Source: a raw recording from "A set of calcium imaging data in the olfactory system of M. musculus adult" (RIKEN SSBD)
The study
The authors use in vivo two-photon GCaMP imaging of sensory neuron cell bodies, their axon terminals in olfactory bulb glomeruli, and mitral/tufted cells, to compare activity during nasal airflow (natural breathing, artificial sniffing or continuous flow) and during odors at several dilutions.

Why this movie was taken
It is one trial of a concentration series with amyl acetate and ethyl hexanoate, here amyl acetate 1:2700 (inferred from the file label), in a living, tracheotomized mouse. GCaMP3 reports calcium in mitral/tufted cells, probably dendrites in glomeruli (inferred). Artificial sniffing is about one cycle per 0.6 s (inferred). Odor onset was not recorded; about 55 s is an estimate from sampled trials of the series. Both panels show the same 509 x 24 µm strip, 0.66 µm per displayed pixel. Top: fluorescence in gray. Bottom: dF/F against the 48-53 s mean: black no change, red +30%, yellow +80%, white +150% or more, blue -25%, cyan -50%. There are 207 frames, 0.106 s apart, each averaging 3 scans, from 48.0 to 69.8 s of a 73 s recording. Both panels are smoothed; there is no motion or bleaching correction.

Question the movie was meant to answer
Does fluorescence in the strip change around the estimated odor time or with the sniff cycle, and if so where, in which direction and for how long?

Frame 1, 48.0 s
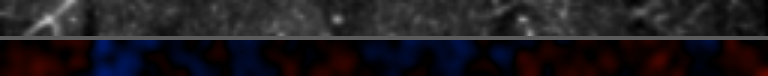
Mitral and tufted cells, the olfactory bulb's output neurons, are at rest here, before the estimated odor time. Each usually sends an apical dendrite into one glomerulus, where axons of sensory neurons sharing one odorant receptor release glutamate onto its tuft. Depolarization and spiking let calcium in, and GCaMP3 brightens; periglomerular and short-axon cells supply inhibition that can lower it. Because sensory neurons also respond to airflow, artificial sniffing alone can drive these cells rhythmically. The trial asks what amyl acetate at 1:2700 adds to, or takes from, that drive.

The strip crosses fine-textured neuropil, probably several glomeruli. A bright, branching process at one end is probably a dendrite, and the compact bright spots farther along may be dendrites cut in cross-section or small cell bodies.

Calcium is near baseline: nearly all tissue lies within about 8% of the 48–53 s mean. The neuropil beside the branching process is about 4% below it, while patches around that process and toward the far end are about 3% above. These could reflect different glomeruli at different sniff phases, but noise or slight tissue motion could produce the same mosaic in dim neuropil. One frame cannot show rhythm; the roughly six frames per sniff that follow can.

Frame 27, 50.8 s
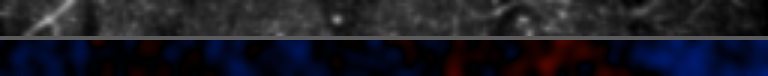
The mitral/tufted cells are at rest, but they already beat with the artificial sniff. Calcium around the branching process peaks every 0.6 s, at 48.1, 48.7, 49.3, 49.9 and 50.5 s, reaching about 4–11% above its mean and falling 4–8% below between. The rest of the strip swings with smaller or less regular excursions. The patches seen at 48.0 s were therefore passing moments of this cycle, not steady differences between glomeruli. Nasal airflow probably drives it, since sensory neurons are partly mechanosensitive and rhythmic air movement entrains them without odor (PMC7378796).

The regions are not quite in step. The far end tends to turn up to about 0.1 s earlier, so near 49.4 s it is already slightly below its mean while the branching process and the neuropil farther along are 5–7% above; at 50.8 s it has dropped about 8% while neuropil around the bright cluster is still slightly high. Different glomeruli probably receive airflow-driven input at different phases. Breathing-linked tissue motion could share the rhythm, but the thin process and the neuropil around it brighten by the same fraction, which a small focus shift would not readily produce.

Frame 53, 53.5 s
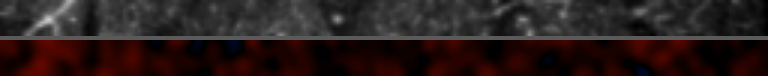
The mitral/tufted population keeps its sniff-locked resting beat, with no lasting shift. The new information is that the swings have borders. The rounded neuropil between the lone compact spot and the next cluster of bright profiles, roughly 100 µm across, changes largely as a unit. It peaks at 51.2, 51.7, 52.4, 53.0 and 53.5 s, about one sniff apart, from about 6% below its mean at 52.1 s to 10% above at 53.0 s, while the bright cluster is then slightly below. That size fits a mouse glomerulus, where tufts share one receptor's input and local inhibition, so this is probably one glomerulus with its own timing and strength of airflow-driven input.

The strength varies from sniff to sniff and place to place. At 51.7 s the neuropil toward the branching process rises 6–10% while the bright cluster dips slightly. By 53.5 s nearly the whole strip is 1–7% above its mean, within the resting range, so this is no odor response. Such coherent, bordered swings are not random noise, and local differences of sign argue against one strip-wide focus shift, though motion may contribute.

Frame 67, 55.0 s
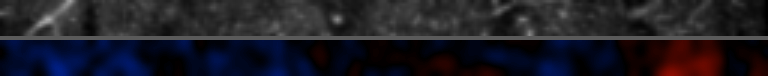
Mitral/tufted calcium is still following the resting sniff beat, and no strong odor response has begun by about the estimated odor time. The rounded neuropil between the lone spot and the bright cluster falls about 7% below its mean with nearly the whole strip at 54.5 s, rises to about 10% above at 54.8 s and is back at its mean at 55.0 s. This matches its burst at 53.0 s, three sniffs earlier, in size and borders, which supports a single glomerulus whose tufts share each pulse of input.

The far end does something new. A patch there about 45 µm across, 6–7% below its mean at 54.8–54.9 s, reaches 10% above at 55.0 s, as tissue around the branching process falls. Its earlier highs, near 54.0 and 54.6 s, put the next one near 55.2 s, so this rise comes early. It could be the first sign of odor, but it is no larger than the highest resting value, and one frame cannot separate the two.

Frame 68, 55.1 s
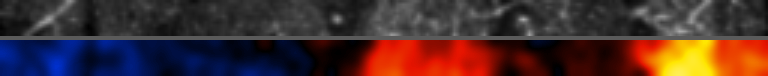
The odor response probably starts here: excitation has reached some glomeruli and not others. In about 0.1 s, calcium in the far-end patch climbs from about 10% to roughly 80% above its mean, while the tissue beyond it jumps from baseline to about 40%. The rounded neuropil rises from baseline to about 30%, filling the same borders as in its resting beat. This is several times any resting swing. Probably an inhalation carried amyl acetate to sensory neurons whose axons converge there, and their glutamate depolarized the mitral/tufted tufts. Fine branching processes stand out at the far end as their GCaMP3 brightens.

The far end therefore leads, and its early rise at 55.0 s was probably the leading edge.

Tissue around the branching process drops further, from about 5% to 11% below its mean. That equals its lowest resting value, at a time when its sniff beat should be turning upward, but one frame cannot show suppression. This selectivity and the larger rises make a strip-wide focus shift unlikely, but persistence is untested.

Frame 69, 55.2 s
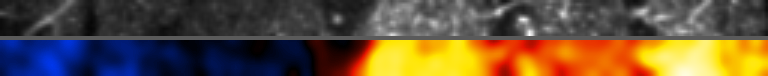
Excitation is still building and has now recruited the mitral/tufted processes between the two early responders. That middle neuropil, with its cluster of bright profiles, was about 5% above its mean at 55.1 s and is now roughly 40–55% above. The rounded neuropil nearly triples its rise, from about 30% to 83%, the far-end patch reaches about 95–130%, and the tissue beyond it about 70%.

The order is far-end patch first, then the rounded glomerulus, then the tissue between. The far end also leads in the 1:900 and 1:8100 trials of this mouse, so its lead is reproducible. Glomeruli whose receptors bind amyl acetate more tightly probably reach threshold earlier in an inhalation, and input latency is known to differ between glomeruli (PMC8059884). Excitation passed between neighbors, or out-of-focus light from them, could also explain the late middle rise, and lags of one frame are hard to rank with GCaMP3.

The strong response stops between the rounded glomerulus and the lone compact spot. Tissue around the branching process keeps falling, to about 14% below its mean and lower than in any resting frame, just when its sniff beat should be rising. Its own drive has probably weakened or been inhibited within the first odor sniff.

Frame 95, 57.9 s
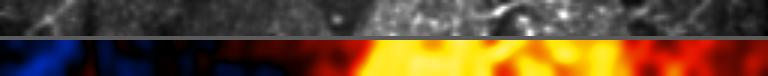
The odor response is sustained for more than 2 s and beats with the sniff from its first cycle. The rounded glomerulus peaks near 119% above its mean at 55.4 s, reaches its maximum of about 142% on the next pulse at 55.9 s, then 141, 137 and 133% at about 0.6 s intervals, with troughs near 90–107%. Its value near 91–114% at 57.9 s is the fall into a trough. Each inhalation probably delivers a fresh pulse of amyl acetate before GCaMP3 has decayed. The middle neuropil follows, peaking at about 127% at 55.9 s.

The far end fades instead. Its pulses fall from at least 150%, the top of the scale, at 55.6 s to 123, 100 and 77% by 57.5 s, with about 30–40% left at 57.9 s. Receptor adaptation or local inhibition could do this; glutamate input itself adapts in some glomeruli and not others (PMC8059884).

Around the branching process, calcium averages about 15% below its mean through 57 s, up to 28% along the process, then partly recovers. Resting averages never left about 3%, so this is a real lasting decrease. It recurs with ethyl hexanoate, when the strip's other glomeruli stay near rest early on, so it does not require inhibition from them; reduced airflow-driven input is as likely. The lone spot's surroundings rise slowly to about 20–24%; they also brighten in those trials while the rounded glomerulus stays at rest, so a response of their own is possible.

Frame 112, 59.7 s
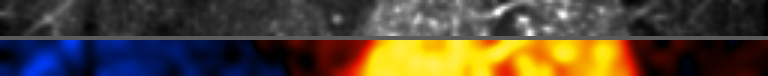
The rounded glomerulus holds a steady sniff-by-sniff response while the far end runs down. Calcium in the rounded glomerulus peaks at about 127–133% above its mean at 58.3, 58.9 and 59.5 s, with troughs near 90% between them. The middle neuropil keeps the same beat, peaking near 100–108%. The far end beats too, but about 0.1 s earlier, the order it also showed at rest and at odor onset. The 0.6 s spacing matches the sniff, so each inhalation probably delivers a pulse of amyl acetate that drives the tufts before GCaMP3 has fully decayed from the last one. Borders stay fixed and poorly responding neuropil swings much less, which argues against focus shifts alone.

Far-end pulses shrink from about 61% at 58.2 s to 40% and 24%, and its troughs come to within about 3% of baseline by 59.7 s, probably through adaptation or local inhibition.

Around the branching process, calcium touches its mean at the 58.4 s sniff peak, then falls to about 14% below at 59.3 s, and the neuropil beside it falls almost as far. The dip barely reaches the tissue next to the lone spot. Lateral inhibition could produce it, but so could reduced airflow-driven input: in other mice, mitral/tufted suppression nearly always came with reduced glutamate drive (PMC8059884).

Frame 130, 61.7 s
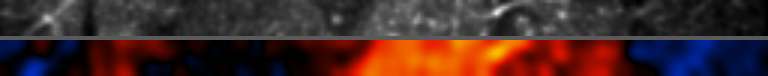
The amyl acetate drive is probably ending, and the glomeruli change in opposite directions as it does. Through 61.0 s the sniff rhythm continues: calcium in the rounded glomerulus peaks near 125% above its mean at 60.1 and 60.7 s, falling to about 80–85% between. The next peak, 61.3 s, reaches only about 109%, and the middle neuropil's peak drops from 95–99% to 65%. By 61.7 s they are near 45% and 17%, well below earlier troughs, as expected if inhalations no longer deliver enough odor while GCaMP3 decays. Odor offset was not recorded.

The neuropil around the branching process, about 10–15% below its mean until 61.0 s, rises to 12% above at 61.4 s, and the neuropil beside it to 20%, above any of its resting values, before fading. This is a brief rebound as the odor ends. It appears in all five trials opened from this mouse, including ethyl hexanoate trials in which the far end and middle neuropil were hardly excited, so release from their inhibition is not required; a surge of airflow-driven input or an off response are alternatives.

The far end, which responded first, makes almost no pulse at 61.3 s and now dips about 11% below its mean, perhaps through lingering adaptation or inhibition.

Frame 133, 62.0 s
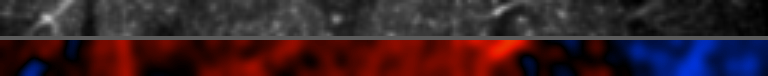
The amyl acetate response has nearly ended in the rounded glomerulus, because its mitral/tufted tufts miss a beat: after the 61.3 s peak, the next was due near 61.9 s, but calcium keeps falling, from about 45% above the mean to 33%, then about 15% by 62.0 s. The sniffs themselves have not stopped, since tissue around the branching process still peaks at 61.9 s, half a second after its rebound. Inhalations therefore probably no longer bring enough odor, and GCaMP3 reports mostly calcium clearance. Two-thirds of the signal goes in about 0.3 s, quick for GCaMP3, so inhibition may add to the fall.

The bright curved process at the near edge of the middle neuropil decays last, still about 30% above its mean, perhaps because it clears calcium more slowly. The rest of the middle neuropil is back near baseline.

The far end misses its beat too and sinks to about 14% below its mean, lower than at rest, an after-depression that lost airflow drive, adaptation or inhibition could produce. Neuropil from beside the branching process to the lone spot stays up to about 10% above, at the top of its resting range, as the rebound fades.

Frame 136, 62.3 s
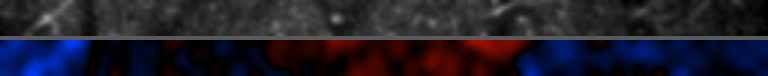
The odor-driven glomeruli are near rest, while the poorly responding tissue carries on with its sniff beat. Around the branching process, mitral/tufted calcium falls over about 0.3 s from slightly above its mean to roughly 12% below, and neuropil toward the lone spot slips from about 9% above to baseline. The fall follows the sniff peak at 61.9 s by about 0.4 s, so it is probably the trough of airflow-driven input rather than renewed suppression: it is as deep as the odor-time dip only for a moment, whereas that dip lasted sniff after sniff. The rebound at 61.4 s is over.

The rounded glomerulus keeps only about 6% of excess, and the curved process fades to about 13%, consistent with residual calcium clearance. No new sniff pulse appears in the rounded glomerulus. Middle neuropil beyond the curved process drops about 5% below its mean, while the far end recovers in one frame from about 16% to 5% below, so the whole strip is not simply dimming.

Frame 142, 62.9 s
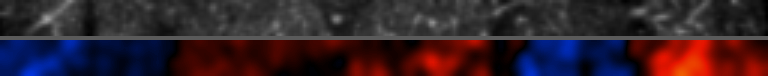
The far-end mitral/tufted processes are excited again, while their former partners stay near rest. Their calcium rises about 9% above the mean at 62.5 s, returns to baseline by 62.7–62.8 s, then jumps to about 30% in one frame, making fine branches stand out. The interval fits one sniff, so this is probably inhalation-driven. It is reproducible in kind: the far end rekindles near 62.7–63.0 s after all three acetate dilutions opened here, but forms no such series after ethyl hexanoate, which favors an effect of amyl acetate, such as residual odor acting on recovering receptors, over plain airflow or a spontaneous burst. The after-depression lasted only about a second.

The rounded glomerulus is about 11% above its mean, with patches to 20%, too little to call a response.

Calcium around the branching process rises to its mean at 62.5–62.6 s and falls about 11% below it at 62.8 s, continuing the 0.6 s beat present since the start. Middle neuropil settles about 9% below its mean, and the curved process finishes decaying.

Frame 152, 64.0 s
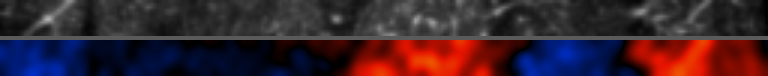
The far-end mitral/tufted processes are now firing a second series of sniff-locked pulses, well after the main response ended. Their calcium peaks near 47% above the mean at 63.1 s and 67% at 63.7 s, falling to about 17% between and 30% at 64.0 s. The 0.6 s spacing makes a single spontaneous burst unlikely. Residual odor reaching a sensitive glomerulus that has recovered from adaptation could explain it.

Calcium around the branching process returns to its mean at 63.1 and 63.7 s and dips 10–14% below between and at 64.0 s, keeping the same beat at each inhalation.

The rounded glomerulus rejoins, but gradually: it climbs over about 0.4 s from 9% at 63.7 s to 26% at 64.0 s within its usual borders, while the far end is falling. It is thus rising at the phase when the rest of the strip, and its own earlier beat, would be low. These opposite changes argue against a uniform focus shift and suggest delayed input or inhalation-locked inhibition. Middle neuropil stays about 9% below its mean, up to 14% in patches, with hardly any rhythm, perhaps through lasting inhibition, lost tonic drive or drift.

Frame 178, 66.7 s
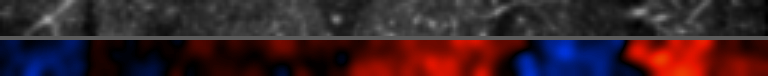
The late excitation continues in both responsive glomeruli, but they are driven at different phases and the far end is weakening. Far-end mitral/tufted calcium pulses once per sniff, with peaks of about 65, 62, 53, 51 and 37% above its mean at 64.2, 64.8, 65.4, 66.1 and 66.6 s and troughs near 18–28%. The tissue beyond it follows, its peaks falling from about 37% to 18%. Waning residual odor or renewed adaptation could account for this.

The rounded glomerulus beats at the same rate but nearly opposite: it peaks at 64.1, 64.7, 65.3, 65.8 and 66.5 s at about 27–34%, roughly 0.4 s after each far-end peak, and dips to about 18–23% just after them. During odor it had followed the far end by only 0.1 s. Its dips now fall where its peaks used to be, as if each inhalation briefly inhibited a raised tonic level; later input is the alternative. The same shift occurs in the other two acetate trials, so it is not chance.

Tissue around the branching process averages about 7–11% below its mean, with peaks near 4–9% below, still locked to the sniff. Middle neuropil stays about 9% low with hardly any rhythm.

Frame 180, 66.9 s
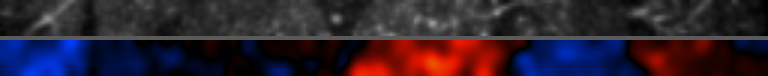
The far-end mitral/tufted processes are already past their weak pulse, while the rounded glomerulus starts its own later rise. Far-end calcium drops from about 27% above its mean to 16%, then 8%, and the tissue beyond returns to baseline. This pulse peaked just before, at 66.6 s, with only about 37%, which supports waning drive.

The rounded glomerulus dips from about 18% to 16%, then rises to 22% at 66.9 s. The gain is small for one frame, but the timing is the one it has kept for several sniffs, rising while the far end falls, so delayed input or recovery from inhalation-locked inhibition still fits.

Calcium around the branching process deepens from about 7% to 15% below its mean, and neuropil toward the lone spot slips to about baseline, as expected for the falling sniff phase. The far-end fall is fast for GCaMP3, so breathing-linked motion may add to it, but the opposite change in the rounded glomerulus rules out uniform dimming. Middle neuropil stays about 10% low and essentially unchanged.

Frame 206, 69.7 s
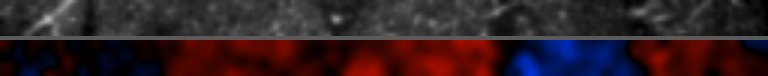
The late excitation is fading but has not ended, and the glomeruli keep their different timing. Far-end mitral/tufted calcium still pulses with every sniff, with peaks of about 29, 21, 22, 18 and 13% above its mean at 67.2, 67.8, 68.5, 69.0 and 69.6 s, and its troughs reach baseline from 68.8 s. This supports weakening drive, probably as residual odor clears.

Around the branching process, calcium peaks at its mean at 67.4, 68.0, 68.6, 69.1 and 69.7 s and falls about 11–13% below between. Its peaks have risen from about 7% below at 66.7 s, so the lasting decrease there is easing as the far end quiets.

The rounded glomerulus keeps its offset beat, peaking at 67.6, 68.3, 68.8 and 69.4 s, mostly about 0.4 s after each far-end peak, while its level declines from about 31% to 22% at the peaks. Delayed input or inhalation-locked inhibition could explain the offset, and its persistent elevation suggests ongoing drive. Middle neuropil stays about 10% low with hardly any rhythm. The same decrease follows the acetate response at 1:900 and 1:8100, which makes random drift less likely as its cause.

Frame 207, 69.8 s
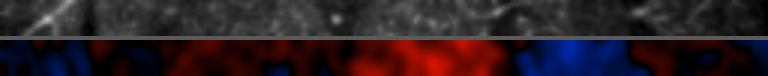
The glomeruli end the movie with the split of the late phase: the far end falls while the rounded glomerulus rises. In about 0.1 s, far-end mitral/tufted calcium slips from about 9% above its mean to 2%. Tissue around the branching process goes from about 1% above to 3% below, and neuropil toward the lone spot loses about half of its 9% excess. The rounded glomerulus instead gains slightly, from about 13% to 17%, within its usual borders.

Each change is small enough to be flicker alone, but all fit the sniff phase each region has kept, which favors inhalation-driven input, with the rounded glomerulus delayed or inhibited at the inhalation phase. Breathing-linked motion could still share that rhythm, though not readily with opposite signs. Middle neuropil stays about 10% low.

The far end has thus nearly lost its late excitation, whereas the rounded glomerulus has not returned to its pre-odor mean by the last frame; continuing drive or slow drift could explain that.

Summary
Mitral and tufted cells receive glutamate from sensory axons in glomeruli, while local interneurons can inhibit them; GCaMP3 reports the resulting calcium. From 48.0 to 54.9 s, calcium beat with the 0.6 s sniff, by about 3–7% in most regions, with the far end about 0.1 s ahead. At 55.0–55.2 s, excitation appeared first in the far-end patch, then in a rounded region probably representing one glomerulus, then in the neuropil between. The far end reached at least 150% at 55.6 s and faded nearly to baseline in its troughs by 59.7 s, probably through adaptation or inhibition. The rounded glomerulus peaked near 142% at 55.9 s and pulsed every sniff until 61.3 s, probably as each inhalation delivered odor. Around the branching process, calcium stayed about 8–15% below its mean, then rebounded above it at 61.3–61.5 s. The main response collapsed between 61.3 and 62.0 s. From 62.9 s, the far end pulsed again, peaking near 67% at 63.7 s, and the rounded glomerulus rose from 63.8 s, out of phase. By 69.8 s the far end was near baseline, but the rounded glomerulus remained about 15–20% high.

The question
Yes, for both time and sniff cycle. Fluorescence rises at 55.0–55.2 s in the far end, rounded glomerulus and middle neuropil; the main response lasts about 4 s at the far end and nearly 7 s in the other two, before a weaker late phase. Around the branching process it falls for about 6 s, well outside its resting averages of within 3%. The 0.6 s rhythm is clear before odor, during it and after it, strongest at rest around the branching process and during odor in the responding glomeruli; middle neuropil nearly loses it late. The onset pattern, the dip and the rebound recur at 1:900 and 1:8100. Without recorded odor or sniff times, a blank trial or correction for axial motion, odor as the cause is well supported but inferred, and inhibition is not shown: the dip also occurs with ethyl hexanoate while the strip's other glomeruli stay near rest early on.

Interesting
1. The far end responds first, fades first, then pulses again from 62.9 s with declining peaks to the end. A sensitive glomerulus may adapt under strong odor and recover afterward. The sequence recurs at three dilutions, but the second series starts at nearly the same time (62.7–63.0 s) in each, which a simple wait for concentration to fall would not predict. Measure odor at the nose, add blanks and image the sensory terminals.

2. After 63.8 s, the rounded glomerulus peaks about 0.4 s after the far end instead of 0.1 s, so its dips fall where its peaks had been. The shift occurs in all three acetate trials and in neither hexanoate trial. Confidence is high for the timing, low for the mechanism: inhalation-locked inhibition or later input. Record sniff phase and block local inhibition.

3. Middle neuropil changes from excitation to about 10% below its mean from 62.7 s to the end, almost without rhythm. It recurs after the response at the other two acetate dilutions, so random drift is less likely than lasting inhibition or lost tonic drive. Confidence in a biological cause is moderate. Motion-correct with a calcium-insensitive red marker, and compare blank trials with local GABA-receptor block.

